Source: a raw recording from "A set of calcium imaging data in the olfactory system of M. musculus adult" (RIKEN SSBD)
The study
In vivo two-photon GCaMP imaging of the adult mouse olfactory system, covering sensory neuron cell bodies, their axon terminals in olfactory bulb glomeruli, and mitral/tufted cells. The recordings compare activity during nasal airflow (natural breathing, artificial sniffing or continuous flow) and during odors at several dilutions.

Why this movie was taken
It is one full-field odor trial of a series. A living, tracheotomized mouse expresses GCaMP3 (brighter when calcium rises), inferred to be in mitral/tufted cells, seen as dendrites in olfactory bulb glomeruli. The odor is nonanone, 1:100 (dilution inferred from the file name), with artificial sniffing, one cycle per 0.6 s (inferred). Stimulus times are not recorded; onset is inferred at about 55 s, offset is unknown. Both panels show the same 509 x 509 µm field. Left: fluorescence in gray. Right: dF/F against the mean of 48-53 s; black no change, red to yellow to white increases, blue to cyan decreases. 88 frames, 0.429 s apart, 3-frame running mean, cover 39.9-77.3 s of an 81 s recording. There is no motion or bleaching correction; single sniffs are not resolved, and fast flicker or banding may be aliasing.

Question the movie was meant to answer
Does fluorescence in this field change around the inferred odor period and, if so, where, when and in which direction?

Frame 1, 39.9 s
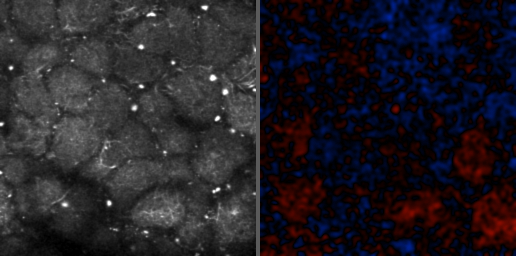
The glomerular layer of a living mouse's olfactory bulb is packed here with about two dozen rounded glomeruli, many roughly 70-110 µm across. From other work, each glomerulus collects axons from sensory neurons expressing one odorant receptor. Those axons release glutamate onto the apical tufts of mitral and tufted cells, while periglomerular and short-axon cells regulate transmission within and between glomeruli. GCaMP3, inferred to be in the mitral/tufted cells, gives each glomerulus a diffuse glow from interwoven dendrites; a few processes are bright enough to trace, and the dim borders are probably periglomerular tissue and vessels.

Nonanone, a ketone, should engage only receptors that bind it, so the trial asks which glomeruli gain or lose calcium when it arrives on the artificial sniffs.

At this moment, about 15 s before the inferred odor onset, the network is at baseline but not uniform. Several glomeruli sit slightly above their 48-53 s reference, and others slightly below. Because the stronger elevations fill whole glomeruli, they probably reflect shared dendritic activity, spontaneous or driven by airflow, that will fall before the reference window; slow drift or bleaching could contribute. The scattered speckle elsewhere is within noise, so no odor response can be read yet.

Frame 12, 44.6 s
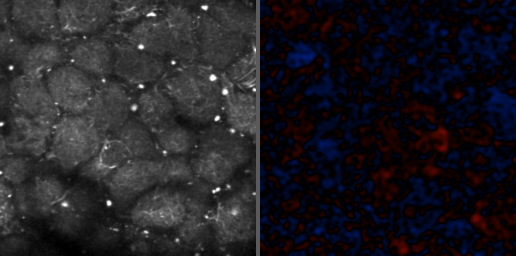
The glomeruli are still at rest, but their dendritic calcium wanders up and down on a scale of about one to a few seconds, each on its own schedule. The corner glomerulus, the strongest at the start, stays elevated until about 41.6 s and is near reference by 42.5 s. Its neighbour toward the field centre settles sooner, by about 40.8 s, while a glomerulus on the opposite side stays raised until about 42.9 s. One at the edge rises near 42.5 s and is below reference at 44.6 s.

This staggered, two-way behaviour argues against bleaching or uniform drift as the main cause, which the earlier note left open. It probably reflects spontaneous or airflow-driven input shared by sister mitral/tufted cells within a glomerulus, though undersampled sniffing could contribute. The slight central rise at 44.6 s is partly edge-shaped, so tissue movement may explain it. These swings set the background that an odor response must exceed.

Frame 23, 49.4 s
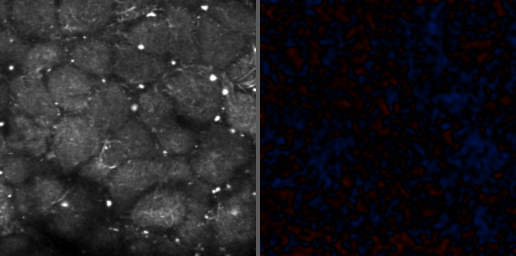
The glomeruli are still at rest, and their mitral/tufted dendrites keep drifting through small calcium swings with no sustained response. A dendrite-rich corner glomerulus rises to a peak near 46.3 s, is close to reference by about 47 s, and falls below it at 48.5 s before largely recovering by 49.4 s.

The schedules are not fully independent, which qualifies the earlier note. A large glomerulus and its neighbour at the edge are both raised at 45.5 s and both lowered at 47.6 s, while the corner glomerulus follows different timing. Nearby glomeruli may share airflow-driven input or be linked by short-axon cells, but aliased sniffing or slight tissue movement could also produce this. The central, partly edge-shaped rise has faded by 46.3 s without spreading.

The quiet at 49.4 s is partly built in, because this moment lies inside the 48-53 s reference window; it does not show that the network has become silent.

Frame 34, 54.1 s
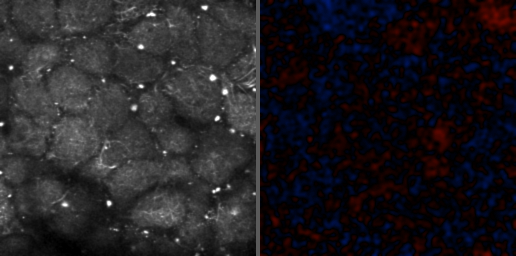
The glomeruli remain in their fluctuating baseline, with brief dendritic calcium rises appearing in one glomerulus after another. At 50.2 s the densely branched glomerulus and one at the field edge are raised; by 51.1 s the branched one is below reference, while the large glomerulus beside the edge one has risen. The corner glomerulus follows at 51.9 s and is low by 53.2 s. This probably reflects brief, shared excitation of sister mitral/tufted dendrites, though undersampled sniffs could set the apparent order.

The large glomerulus and its edge neighbour now peak separately, which weakens the earlier suggestion that they are coupled.

A different corner glomerulus is raised at 53.2 s and more strongly at 54.1 s, when a small interior glomerulus also rises and another near the field's edge is weakly raised. These come just before the inferred 55 s onset and are no larger than the earlier swings. They could be spontaneous or, if that onset is slightly late, the start of an odor response; only persistence would distinguish them.

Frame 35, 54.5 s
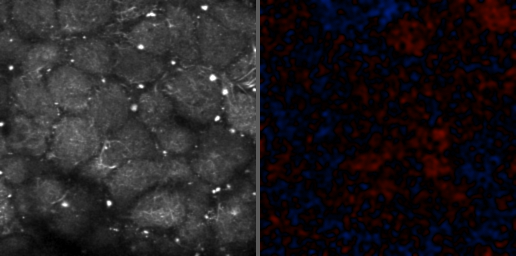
Several neighbouring glomeruli are now slightly raised together, rather than one at a time as in most of the baseline. The glomerulus near the field's edge that was only weakly raised at 54.1 s has strengthened and fills much of its outline. The small interior glomerulus stays up, the one beside it has risen, and a weak band has strengthened next to the bright looping process. The corner glomerulus holds about where it was, while a glomerulus at the same edge of the field remains below reference.

This could be the first dendritic calcium driven by nonanone-activated sensory axons, since GCaMP3 signals build over several hundred milliseconds. However, each rise is still within the baseline range, and the running mean makes these two frames share most of their data. The band crosses glomerular borders, so slight tissue movement may contribute there. A shared airflow-driven swing remains equally plausible until the rises grow or persist.

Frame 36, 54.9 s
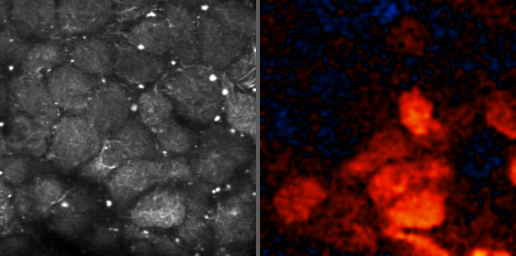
A subset of glomeruli has abruptly switched on, almost certainly the start of the nonanone response. The densely branched glomerulus, its neighbour toward the field centre and a small central glomerulus rise by roughly 25-40%, well beyond any baseline swing (about 10% at most), and the first and last visibly brighten in raw fluorescence. Others at the side and lower edges join more weakly or partly out of view. Probably, ketone-sensitive axons are releasing glutamate onto sister mitral/tufted tufts, whose depolarization and spiking admit calcium. The rises fill glomerular outlines, so tissue movement is an unlikely cause.

Many glomeruli remain near reference, including the large one beside the central responder, but it is too early to call this selectivity. The calcium signal is weaker on one side of individual responders, as if the line-by-line scan reached them while the response was still starting; glomeruli on the side scanned earlier, probably the upper part, may simply not have been caught yet. The few slight decreases are baseline-sized, so inhibition is not shown.

The weakly raised glomerulus near the field's edge persists and strengthens a little, so its rise at 54.5 s may have been early input or a swing on which the response will build. The corner one has weakened. The band beside the looping process has grown to about 15-20% and may have been an early response.

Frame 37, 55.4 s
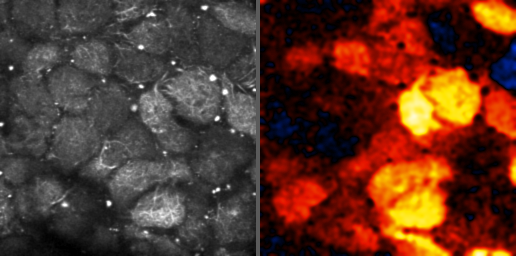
The nonanone response is both strengthening and recruiting more glomeruli. The large glomerulus beside the central responder was near reference at 54.9 s but is now strongly active, and a glomerulus in the upper corner has also switched on; both visibly brighten in raw fluorescence. The earlier apparent sparing of the large glomerulus was therefore only a delay.

The small central glomerulus is now the strongest, at about +110%, and the densely branched one and its neighbour keep rising, while the weaker lower-side glomerulus climbs more slowly. Weaker rises appear in several upper glomeruli. The one-frame lag should not be read as a fixed difference in receptor sensitivity: the line-by-line scan probably samples the upper glomeruli before the lower ones, and in two repeats of this odor the large and small central glomeruli rise within about 0.1 s of each other. A true lag of a fraction of a second, or recruitment on a different part of the sniff, remains possible for the large glomerulus here.

An edge glomerulus and an upper interior one now fall below reference across much of their outlines. Inhibition by periglomerular or short-axon cells, or loss of tonic sensory input, is possible, but only persistence would separate either from a baseline swing.

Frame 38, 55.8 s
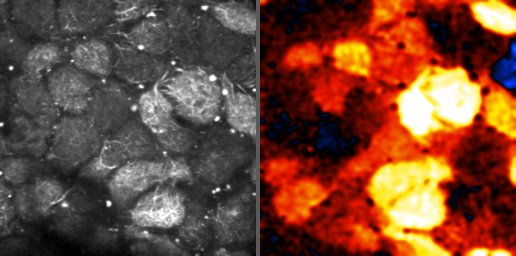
The nonanone response is still growing, and a second tier of glomeruli is now following the strong responders. The central pair reaches or nears the top of the dF/F scale, so its ranking can no longer be read, with the densely branched glomerulus close behind at about +130%; raw fluorescence confirms that their dendrites have brightened. The upper-side glomerulus that was weakly active at 55.4 s has risen sharply and its neighbour more modestly, while one just below them, then near reference, has switched on. The lower-side glomerulus keeps climbing too. Probably, less sensitive receptors are being recruited as odor builds over successive sniffs, with calcium accumulating in dendrites already active. The weak rise between glomeruli may include out-of-focus light.

The edge glomerulus falls further below reference while its neighbour rises to about +70%, making odor-evoked inhibition by periglomerular or short-axon cells more plausible; withdrawn excitatory drive could look the same. The upper interior glomerulus has largely recovered, so its dip was probably a baseline swing or has been offset by excitation.

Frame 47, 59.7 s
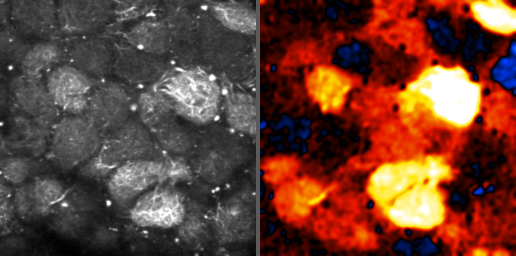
The nonanone response is splitting into transient and sustained glomeruli. The upper-side glomerulus peaks near 56.2 s at about +90%, is still near +20% at 58.0 s, when a looping process stands out in it, reaches reference by about 59.2 s and is slightly below it by 59.7 s. Just beneath it, the late responder climbs until about 57.1 s and then declines slowly. The small central glomerulus fades markedly while its large neighbour stays at the top of the scale, its dendrites still bright in raw fluorescence. The densely branched pair declines only modestly, but the glomerulus at the lower edge collapses from about +100% to reference. The edge glomerulus's neighbour, which peaked near +85% at 56.2 s, has lost more than half of its signal.

Such divergence between neighbours argues against a field-wide loss of odor or bleaching. Probably, sensory axons adapt at different rates; in other mice, the glutamate reaching mitral/tufted dendrites also ranges from sustained to rapidly adapting and accounts for much of this diversity (PMC8059884). Periglomerular inhibition may curtail some dendrites further, and the upper-side undershoot would fit inhibition outlasting excitation.

The edge glomerulus has stayed about 15-18% below reference for about 4 s, longer and deeper than the baseline dips, which strengthens the case for odor-evoked suppression. Weaker decreases nearby also persist from about 57.1 s. Lateral inhibition or reduced excitatory drive could explain them.

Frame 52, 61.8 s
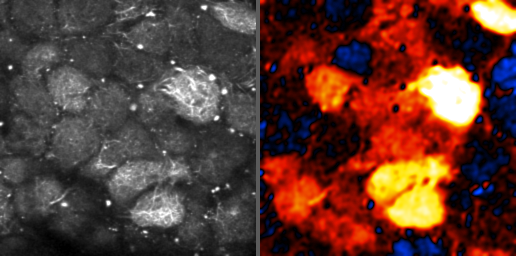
The nonanone response is settling into a slow decline in most responding glomeruli, while decreases below reference spread. The small central glomerulus loses about half its remaining signal, and the late responder and lower-side glomerulus fade steadily. The densely branched pair ebbs slowly; its raw dendritic brightness remains high. The large glomerulus stays mostly clipped at the top of the scale, so a small fall there could be missed. Not all glomeruli decline: the late responder's neighbour toward the field centre has built up to about +30% during the odor, as if its excitation facilitates over many sniffs. Sensory-axon adaptation and presynaptic inhibition by periglomerular cells probably reduce drive gradually elsewhere, though odor withdrawal remains possible.

The edge glomerulus stays suppressed. Its neighbour continues its steady loss of signal from about +30% at 59.7 s to just below reference by 61.8 s. The upper-side glomerulus deepens its undershoot to about -10%. Tissue beside the branched pair slips slightly below reference from about 60.1 s, no further than in the baseline swings. The persistence of the clearer decreases and their confinement to certain glomeruli favour local inhibition or lost excitatory input over bleaching. They lie beside strong responders in some cases, but so do glomeruli that stay active, so proximity alone does not predict suppression.

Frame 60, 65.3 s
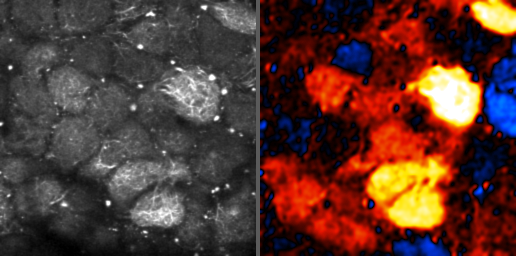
The nonanone response is now mostly a slowly declining plateau, while one glomerulus sinks from strong excitation into the deepest suppression in the field. The edge glomerulus's neighbour has fallen smoothly since its +85% peak at 56.2 s, crossed reference near 61.6 s and reaches about -27% by 65.3 s, overtaking the edge glomerulus, which changes little. Because one continuous decline carries it from peak through reference, no separate late inhibitory event is needed. A resting drive that runs down after the initial burst, such as depletion or desensitization of its sensory input, or a slowly building inhibition, would fit; in other mice, suppressed mitral/tufted calcium usually comes with reduced glutamate input (PMC8059884). Other dips largely hold.

The large and upper-corner glomeruli partly leave the top of the scale, revealing a modest decline that clipping could have hidden. The branched pair hardly changes, the late responder and lower-side glomerulus fade further, and the small central glomerulus comes close to reference. GCaMP3 should decay within a second or two of calcium, so the plateaus imply continuing drive. With no synchronous drop, odor offset is not evident.

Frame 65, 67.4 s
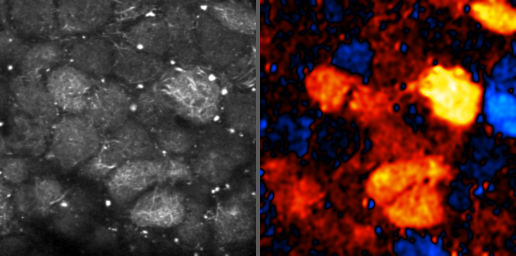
The nonanone response now drops in many glomeruli at once, the first sign consistent with odor offset. The large, upper-corner and densely branched pair barely decline until about 66.6 s, dip at 67.0 s, then fall clearly by 67.4 s, and raw fluorescence dims in the branched pair's dendrites. The weaker glomerulus just above the pair fades in step, and the lower-side one begins to. Earlier divergence suggested local adaptation; this shared timing instead suggests that sensory axons are losing ketone drive together, about 12 s after onset. Calcium clearance and GCaMP3 decay would slow the visible fall.

The drop is not a field-wide dimming: the late responder and its neighbour toward the centre each rise by about 8 points, perhaps through release from inhibition. The step is small but larger than either glomerulus wandered at rest. The edge glomerulus and its neighbour stay suppressed, and a weak new dip appears beside the branched pair. If odor has ended, suppression is outlasting the loss of excitation, at least briefly.

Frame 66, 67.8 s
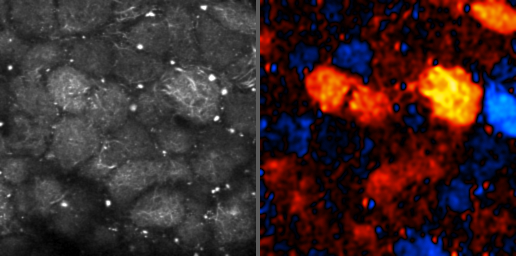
The nonanone response is collapsing in the densely branched pair, whose plateau had been among the steadiest. In one frame the branched glomerulus falls almost to reference and its neighbour to a weak remnant, and raw dendritic fluorescence dims in both. The weaker glomerulus above them and the lower-side one fade too. Because averaging smooths the drop, calcium entry probably stopped abruptly as ketone-driven glutamate release ended, leaving extrusion and GCaMP3 decay to finish the fall. This strengthens the case for odor offset.

The shutdown is unequal. The large and upper-corner glomeruli decline but remain strongly active; they began from higher or clipped levels, and the scan probably samples them earlier in each frame, so their lag may be partly apparent. The late responder and its neighbour toward the centre instead rise, each now about 12 points above its level at 67.0 s. A rise as the others shut down points to release from inhibition, or an offset-tuned excitation, better than to residual odor.

Suppression also diverges. The edge glomerulus partly recovers, while its neighbour stays deeply suppressed and the dip beside the branched pair strengthens slightly. Lingering inhibition could explain the latter, but a baseline swing remains possible.

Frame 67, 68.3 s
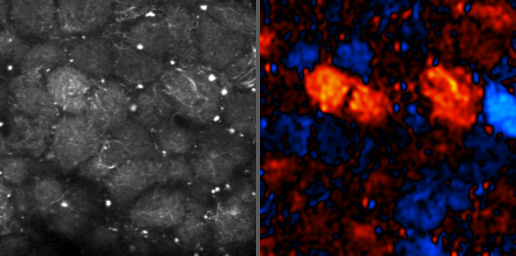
The offset-like collapse now reaches the glomeruli that had held out. The large one loses roughly half its remaining signal and its dendrites visibly dim in raw fluorescence, while the upper-corner one drops to a weak remnant. They trail the branched pair by only about one frame, and scan order and display clipping could account for much of that, so little or no prolonged drive is needed. A bright process in the large glomerulus fades less than the tuft around it, perhaps because that dendrite clears calcium more slowly.

The densely branched glomerulus overshoots to below reference, merging with the dip beside it, and its neighbour keeps only a trace. Periglomerular inhibition outlasting excitation, or an after-hyperpolarization in the mitral/tufted cells, could explain this undershoot.

The late responder and its neighbour toward the centre hold the level they gained during the collapse and are now among the strongest in the field. Release from inhibition or an offset-tuned input may sustain them. The deeply suppressed glomerulus beside the large one barely changes, so its suppression does not depend on that neighbour staying strongly active. The edge glomerulus, by contrast, has recovered about half of its deficit.

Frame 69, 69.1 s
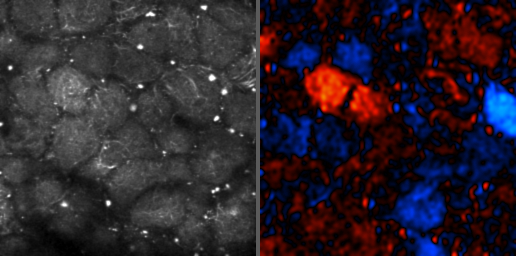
The odor-driven excitation is now nearly gone from the large glomerulus, whose diffuse tuft falls from about +35% to near reference by 69.1 s, mostly within the first frame. A curved process and a few strands stay raised. This supports the earlier idea that some thicker dendrites clear calcium more slowly, since a larger volume per membrane area slows extrusion, though slight movement of a bright process could add to it. The upper-corner remnant also fades; the upper interior tissue beside it rises weakly, to about +13%, perhaps a small rebound.

Suppression is now separating into two kinds. The edge glomerulus, held below reference since 55.4 s, is back within a few percent of it, recovering with the same timing as the loss of excitation. Its inhibition, or its loss of tonic input, therefore lasted about as long as the odor drive. The deeply suppressed glomerulus hardly changes even though its large neighbour has shut down, which fits slow inhibition or lost tonic drive.

The late responder and its neighbour now ebb modestly but remain the strongest in the field. Their rise was brief, as expected of a transient release from inhibition or an offset-triggered burst, with slowly decaying firing afterwards. The densely branched glomerulus stays below reference, making its undershoot more than a one-frame dip.

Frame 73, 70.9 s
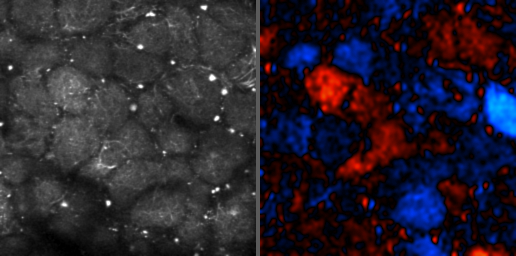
The odor-excited glomeruli are passing from recovery into a weak undershoot. The large one, near reference at 69.1 s, falls below it by 70.0 s and stays there. Its curved process, which had outlasted the tuft, fades mostly within one frame, so any slower calcium clearance delayed recovery by only about a second. As in the densely branched glomerulus, still low, lingering periglomerular inhibition or after-hyperpolarization could reduce resting calcium.

The late responder's neighbour fades to a weak remnant while the late responder declines only slightly, so their prolonged activity is not held jointly; each probably follows its own receptor input or dendritic firing.

Some glomeruli instead switch back on. One at the lower edge, mostly out of view, had returned near reference but climbs from about +6% to +27%, well beyond the baseline swings. Beside the looping process, a glomerulus and an adjoining band rise gradually to about +14%, also just beyond them. In two repeats of this odor both rises follow the collapse at a similar delay, so a rebound tied to the odor, as inhibition lifts, fits better than a chance swing. The edge glomerulus stays near reference, while the deeply suppressed one barely changes, its suppression now outlasting the offset-like collapse by about 3 s.

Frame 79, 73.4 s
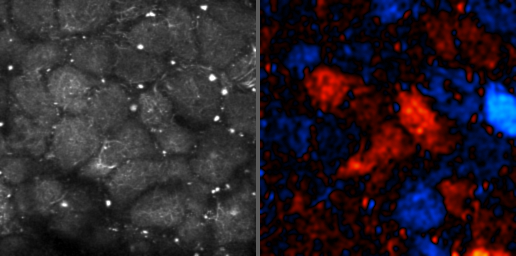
The small central glomerulus switches back on, roughly 5 s after the offset-like collapse and well after its own odor response had faded to reference. It is near or slightly below reference at 70.9 s, weakly raised at 72.6 s, then clearly active by 73.0-73.4 s, when its dendrites also brighten in raw fluorescence. The rise fills its outline, so tissue movement is unlikely. It could be rebound firing as inhibition lifts, or a delayed excitatory input; off-responses are known in some mitral cells (PMC4219419). A chance spontaneous burst is unlikely, because in two repeats of this odor the same glomerulus also reactivates, within about 2 s of the same delay. A glomerulus just below it rises weakly and earlier, by about 71.7 s, and the one at the lower edge, mostly out of view, reaches about +40%, so the late activity is shared by several glomeruli.

The large neighbour stays below reference, so this drive is selective. Of two lowered glomeruli above the late responder, one recovers almost to reference and the other partly, consistent with waning inhibition. The late responder fades slowly and the band beside the looping process persists, while the deeply suppressed glomerulus still does not recover.

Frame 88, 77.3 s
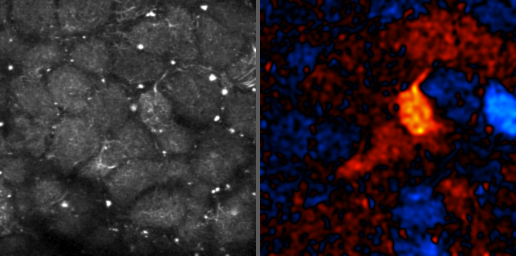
The small central glomerulus sustains and strengthens its late activation, building over about 2.5 s to a peak near 76.0-76.9 s, at about +64%, and easing slightly by 77.3 s. A process leaving its apex activates with it from about 74.3 s, and both brighten in raw fluorescence. This is probably the primary dendrite of a mitral or tufted cell serving the glomerulus, with spikes carrying calcium entry along it as well as through the tuft. Lasting over 4 s and recurring in two repeats of this odor, the event fits prolonged rebound firing or renewed local excitation set off by the odor's end, though fluorescence alone cannot separate them. It is not uniform across glomeruli: the one at the lower edge, which switched back on earlier, is already fading.

The large neighbour stays below reference, so the drive remains selective. The late responder fades to a trace, ending its prolonged response. Several upper glomeruli are weakly raised together by 76.9-77.3 s, close to baseline size.

The deeply suppressed glomerulus has not recovered about 10 s after the offset-like collapse. It falls equally far in both repeats yet starts each recording equally bright, so the loss reverses between trials. That favours lasting inhibition or slowly restored tonic drive over bleaching or tissue drift.

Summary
Each olfactory-bulb glomerulus gathers sensory axons that, from other work, share one odorant receptor; their glutamate excites mitral/tufted dendrites, while local interneurons shape the output. GCaMP3, inferred to be in those dendrites, reports their calcium.

From 39.9 to about 54.5 s, glomeruli showed small, two-way calcium swings of up to about 10%. At 54.9 s the densely branched glomerulus, its neighbour and a small central glomerulus switched on; the large and upper-corner glomeruli appeared one frame later, a lag partly due to scan order, and weaker ones by 55.8 s. Responses then diverged: the upper-side glomerulus was back at reference by about 59.2 s and the small central one close to it by about 65 s, while others held slowly declining plateaus and one built up slowly. The edge glomerulus fell below reference throughout. Its neighbour rose to about +85%, then declined without a break through reference near 61.6 s to about -34%.

Between 67.0 and 69.1 s most plateaus collapsed, probably at odor offset, and some undershot. The edge glomerulus recovered at the same time, while the late responder and its neighbour briefly rose. The late responder faded to a trace by 77.3 s. A glomerulus at the lower edge reactivated from about 70 s and the small central one from about 72.6 s. The deep suppression did not recover within the movie.

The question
The movie answers this clearly for both increases and decreases, and partly for cause. Fluorescence rises in a subset of glomeruli from 54.9 s, matching the inferred onset. The quiet 54.5 s frame and the strong 61.8 s frame show the contrast, and raw fluorescence confirms it. Most increases end by 68.3-69.1 s. Decreases are fewer: the edge glomerulus falls from 55.4 s by about 15% and returns as the plateaus collapse, and its neighbour is deeply lowered at 68.3 and 77.3 s. Two repeats of the same odor in this field show the same pattern of onset, collapse, suppression and late reactivation, so these changes are tied to the trial rather than chance. Bleaching is not evident, and the tissue shifts by less than 2 µm, too little to dim whole glomeruli by sideways movement alone; a focus shift cannot be measured. Without stimulus times or an air-only control, attribution to nonanone itself rests on timing, and offset is inferred. Scale clipping hides some peak sizes, and neither single sniffs nor onset order within a frame is resolved.

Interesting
1. The small central glomerulus responds early, fades during the plateau, then reactivates for over 4 s together with a process at its apex. It does so in the two repeats as well, so I am confident it is a trial-locked late response and not a spontaneous burst. Rebound firing or renewed local excitation could cause it. Blank trials, varied odor durations and simultaneous imaging of its sensory axons would test whether it follows odor offset and where it arises.

2. The glomerulus abutting the large responder was strongly excited, then sank continuously into deep suppression that lasted about 10 s beyond the collapse. The repeats start from the same brightness and fall equally far, so the loss is reversible and I am confident it is biological. Slow inhibition or lost tonic drive could explain it; elsewhere, suppressed mitral/tufted calcium is usually accompanied by reduced glutamate input (PMC8059884). Glutamate imaging, longer recordings and local GABA-receptor blockade would separate these.

3. The late responder and its neighbour toward the centre rose by about 12 points as the other plateaus collapsed, then faded at different rates; both repeats show this too. Release from inhibition or offset-tuned excitation fits the rise better than residual odor alone. I am confident in the timing, not the mechanism. Measured odor offset, axon imaging and GABA-receptor blockade would test it.

